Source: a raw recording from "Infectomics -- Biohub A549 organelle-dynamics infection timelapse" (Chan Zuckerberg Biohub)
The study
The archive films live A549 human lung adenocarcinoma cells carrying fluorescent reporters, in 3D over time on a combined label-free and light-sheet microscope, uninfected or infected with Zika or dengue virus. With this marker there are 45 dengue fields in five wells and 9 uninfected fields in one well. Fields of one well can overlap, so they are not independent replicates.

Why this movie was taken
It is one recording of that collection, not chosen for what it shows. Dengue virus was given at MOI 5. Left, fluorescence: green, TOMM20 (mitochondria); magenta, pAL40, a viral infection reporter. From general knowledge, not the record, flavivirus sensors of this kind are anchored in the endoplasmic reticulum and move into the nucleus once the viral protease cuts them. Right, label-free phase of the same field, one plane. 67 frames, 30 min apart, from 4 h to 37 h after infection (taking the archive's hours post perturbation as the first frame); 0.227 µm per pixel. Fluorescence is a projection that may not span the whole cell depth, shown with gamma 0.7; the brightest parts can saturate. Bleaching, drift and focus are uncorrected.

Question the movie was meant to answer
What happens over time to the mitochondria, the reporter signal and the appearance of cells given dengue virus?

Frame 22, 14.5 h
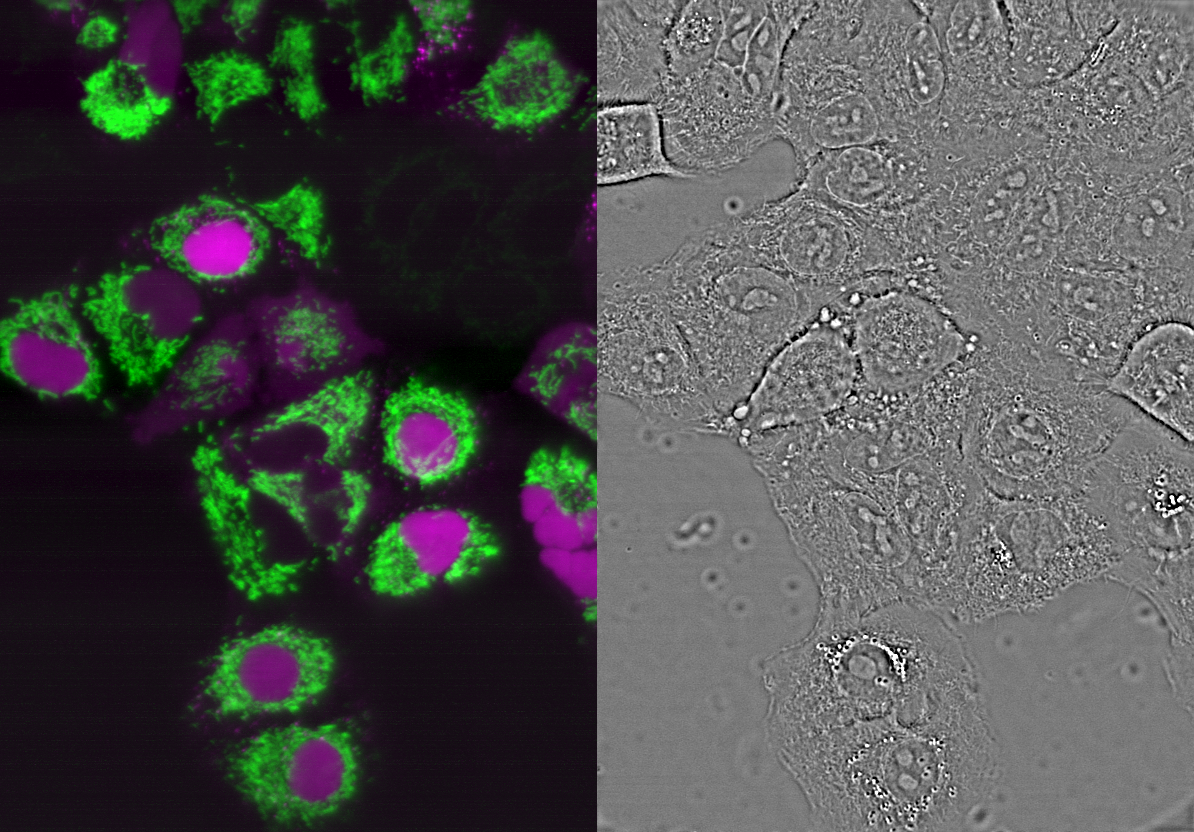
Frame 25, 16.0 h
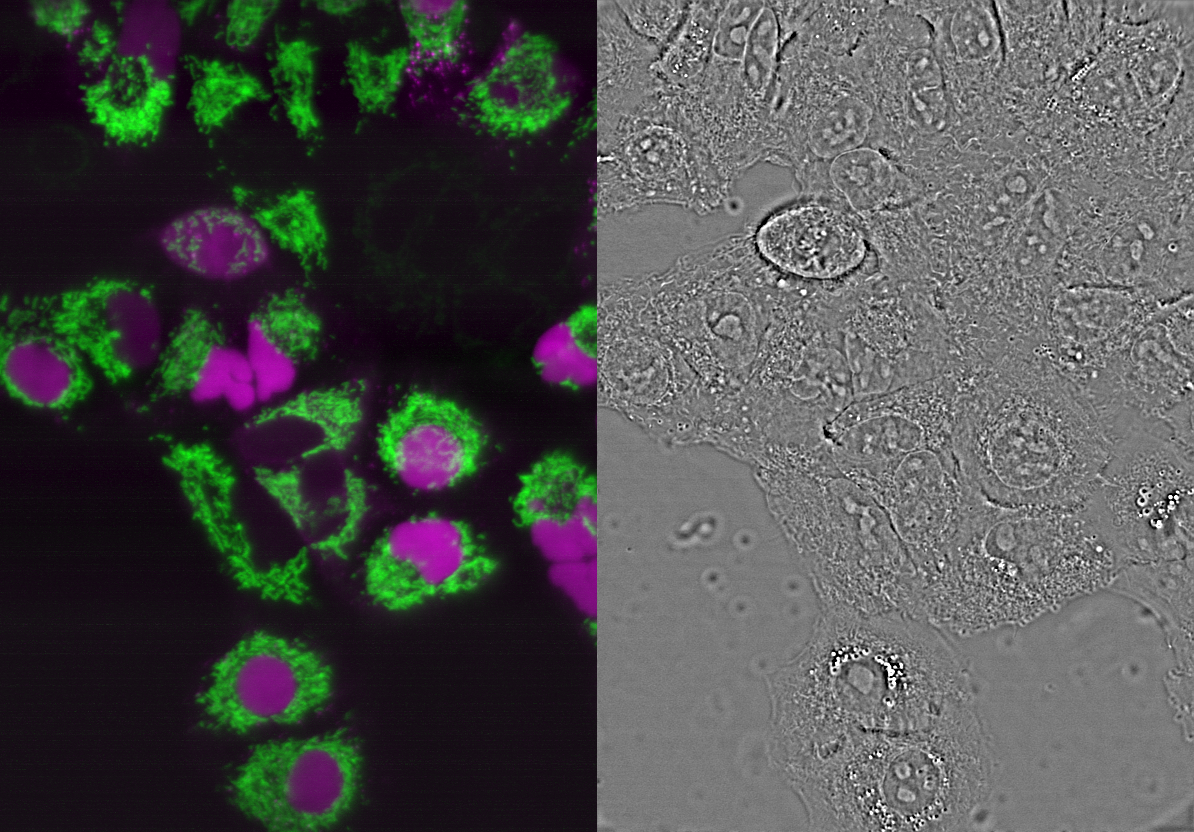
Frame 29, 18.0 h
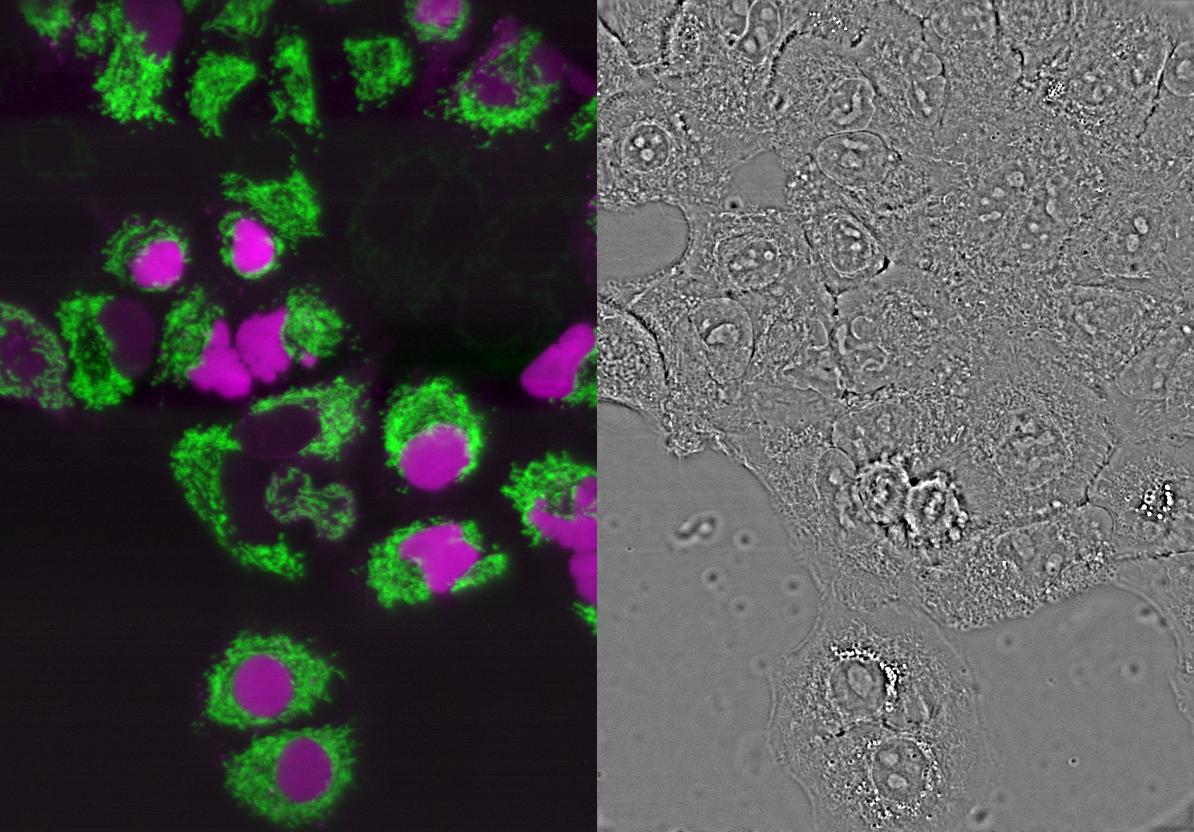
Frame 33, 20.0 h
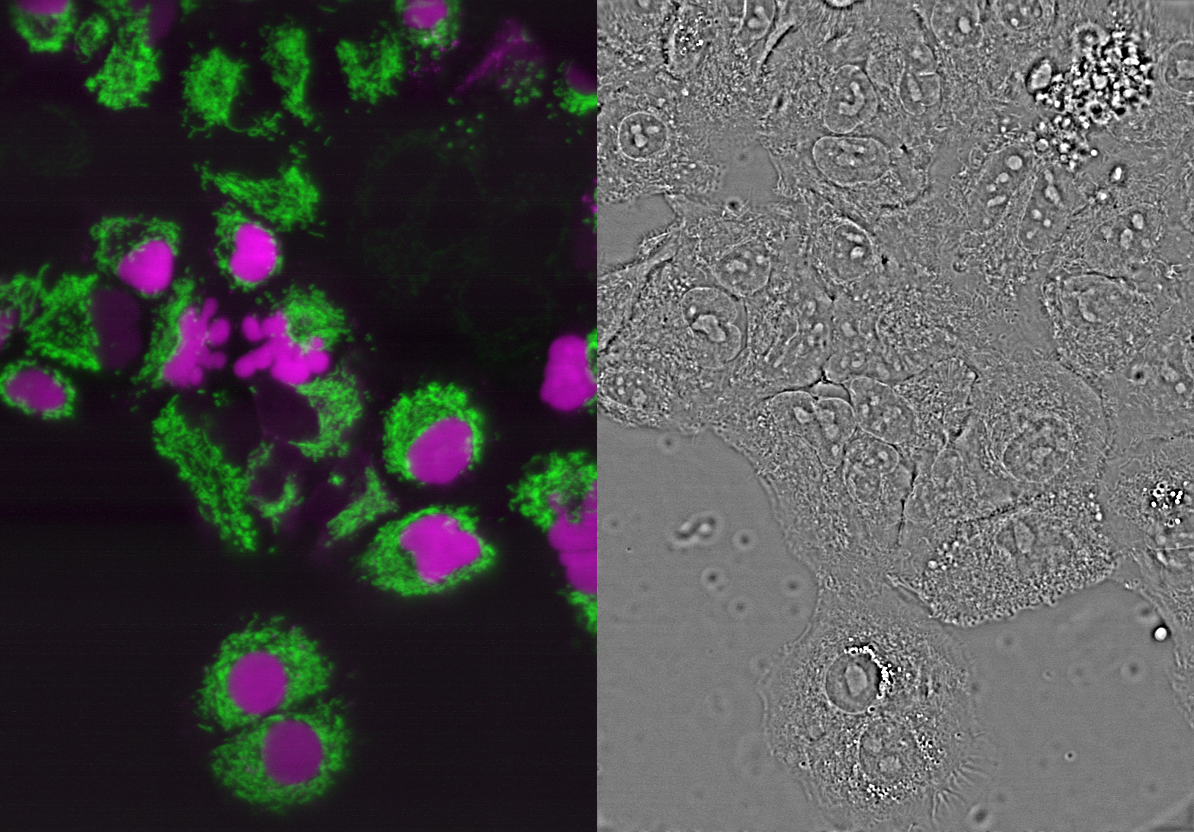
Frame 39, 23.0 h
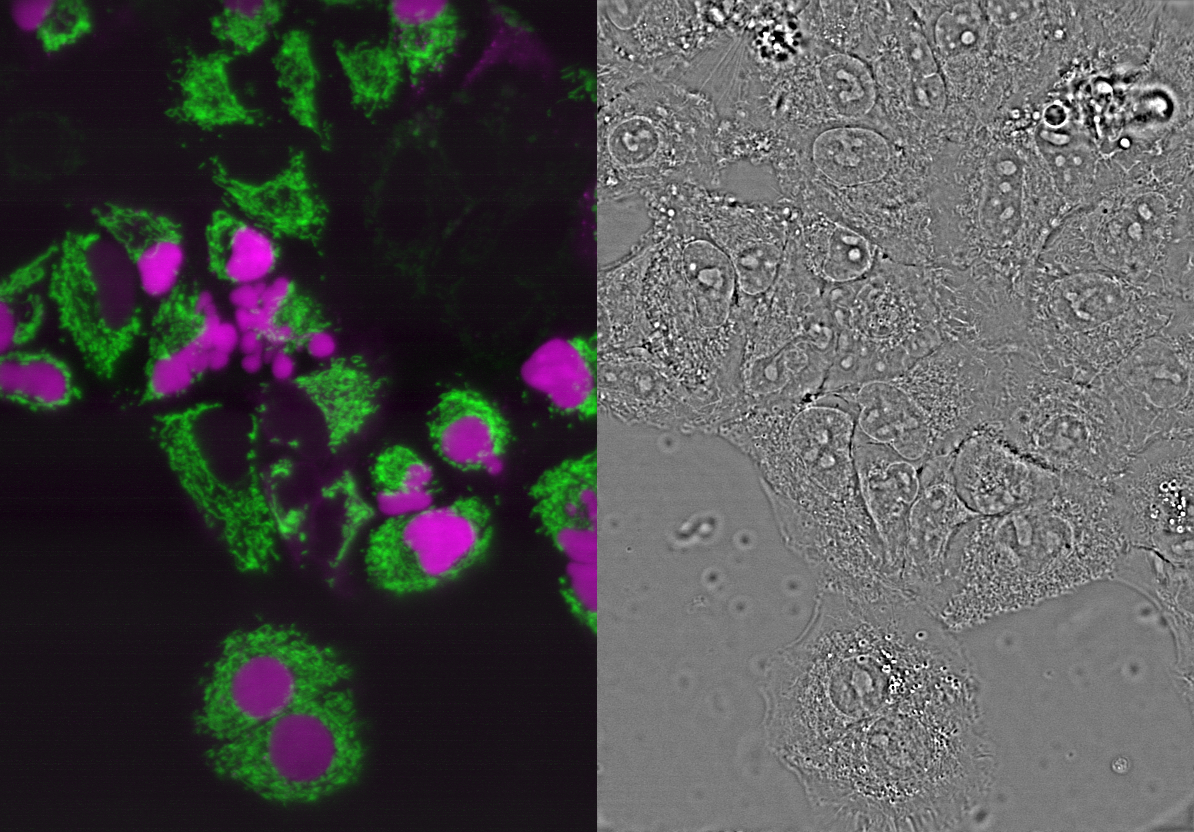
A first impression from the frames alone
Possible interphase nuclear rupture and repair in the most deformed lineage, with slow refilling. Seen: reporter fills the nucleus at 18.0 h, floods the spread cell at 18.5 h (Note 11) and is nuclear again at 19.0 h. At 19.0 h this nucleus still looks dimmer than its sister's, which had matched it at 18.0 h. There is no rounding. From other work, rupture releases soluble nuclear cargo and ESCRT-III with BAF reseals the envelope. The event falls just as lobing deepens, so envelope weakness could underlie both (inference). The cleaved viral sensor happens to act as a rupture sensor here.

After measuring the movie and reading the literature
A lobed nucleus leaks and refills between divisions
In one cell given dengue virus, the nucleus lost nearly all its fluorescent reporter into the rest of the cell within half an hour without rounding or dividing, and took it back over the next 30-90 minutes, which fits (but does not prove) a burst nuclear envelope that was repaired.

A nucleus is sealed from the cytoplasm except through its pores, so a protein held inside it can act as a leak detector. In these cells the reporter becomes nuclear after dengue infection, presumably once the viral protease frees it (general knowledge). No inert nuclear marker or repair protein was filmed, so what follows is a seen leak and an inferred rupture, in one cell.

In the left daughter of a large flat cell that divided at about 14-14.5 h, the lobed nucleus is full of reporter at 18.0 h. At 18.5 h the reporter is spread through the whole cell, and at 19.0 h it is back in one lobed nucleus. The nucleus held 1405 units before; the flooded cell held 1495, within about 10% of nucleus plus cytoplasm before, so most reporter moved rather than vanished. Cytoplasmic signal rose about sevenfold and was at its earlier level by 20.0 h. The sister and neighbours showed no loss; small brightening of 3-7% and a local change in mitochondrial sharpness at 18.5 h do not explain the change. The cell did not round, whereas 3 of 3 divisions measured in the film did. It persists to 37 h, while the sister that did not leak breaks apart at 34.5 h. A projection of part of the depth could bias totals but would not flood one cell to its edges.

Rupture followed by resealing is the best explanation, about 80% likely. A passing failure of nuclear transport is the main rival: dengue NS3 is reported to damage pore proteins. One cell collapsing and recovering within an hour fits it less well.

Two parts of the first reading do not hold. Refilling is not slow: about 78% had returned by the next frame and all by 1.5 h. The nucleus does stay dimmer than its sister's, mainly because the sister gained reporter; why the left cell did not gain too is unknown. And lobing alone does not explain the leak: the sister was equally lobed and kept its contents.

Screens of five further movies, four dengue and one uninfected, gave 0 of 5 with a second convincing case, though only the larger hits were viewed. Uninfected cells cannot be compared because their reporter is not nuclear. Nothing ties the event to dengue.

The record has no paper. The nearest work, on NLS reporters in HT-1080 cells, finds infrequent rupture in unmodified cells (5-10%), recovery near 23 min and survival; blebs that rupture typically form within 12 h of division. I found no live example in a dengue-infected cell, so this is a single new case of a known kind.

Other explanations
1. Transient failure of nuclear transport or pore barrier, for example from pore proteins cut by dengue NS3 (PMC7354628): about 12%. For: pore damage in infected cells is published, and the sensor presumably relies on import. Against: nearly all lost within one frame and most regained within the next, in one cell only. Not excluded without an inert nuclear marker.
2. Mitosis or aborted mitosis: about 4%. For: flooding resembles the post-mitotic frame 22 of this lineage. Against: no rounding in f28-32, one nucleus after, only about 3.5-4 h after the last division. A very brief entry between frames is not strictly excluded.
3. Focus, drift, bleaching, projection, display or frame splice: about 2%. A partial-depth projection could lose a nucleus, but could not at the same time raise the cytoplasm sevenfold to the cell's edge in one cell. It could bias the totals.
4. Cell death: below 1%; the cell persists to 37 h, and dying cells here bleb and fragment.
Light damage versus a spontaneous rupture is not separable; it changes the cause, not the event.

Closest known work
Nearest, opened in passages: PMC4962089. Same readout, an NLS fluorophore leaking and recovering; wild-type HT-1080 cancer cells ruptured infrequently (5-10%), mean recovery halftime 23 min, ruptures not lethal; a bound marker separates rupture from focus. Differs: no virus, and this movie lacks that marker. What is left as new: one apparent case in a dengue-exposed A549 cell, read through a viral protease sensor.
PMC13761373 (opened in passages): NLS-GFP, blebs usually form within 12 h of mitosis and then rupture. Similar timing; differs in blebs rather than whole-nucleus lobing, no virus.
PMC8928808 (opened in passages): A549 nuclei, lamin-B diluted at high curvature; rupture favoured by curvature. No virus.
PMC9640912 (opened in passages): protease-released NLS reporter for dengue, same sensor class; no rupture in the passages read.
PMC7354628 (opened in passages): dengue and Zika reduce nucleoporins, nuclear envelope altered in Zika; no live transient leak in the passages read.
PMC10766649 (opened in passages): SUN2 and cytoskeleton in flavivirus replication; no rupture in the passages read.
PMC12669966, PMC8657813 (abstracts only): rupture of blebs; ESCRT repair.

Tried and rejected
Slow refilling: rejected; 78% of the total back within one frame, all by 1.5 h.
Most deformed nucleus breaks: not supported; the equally lobed sister kept its content.
First flood detector was swamped by moving nuclei, 110 hits in the main movie; replaced by a masked version.
B3 f52-54 looked similar at first but shows a rounded cell and two daughter nuclei.
Rupture rate in uninfected cells: not measurable; the 82 bright objects in A2 were judged mostly perinuclear reporter and not used.
Not run: 3D volume totals (raw stack not available here), any independent nuclear marker.

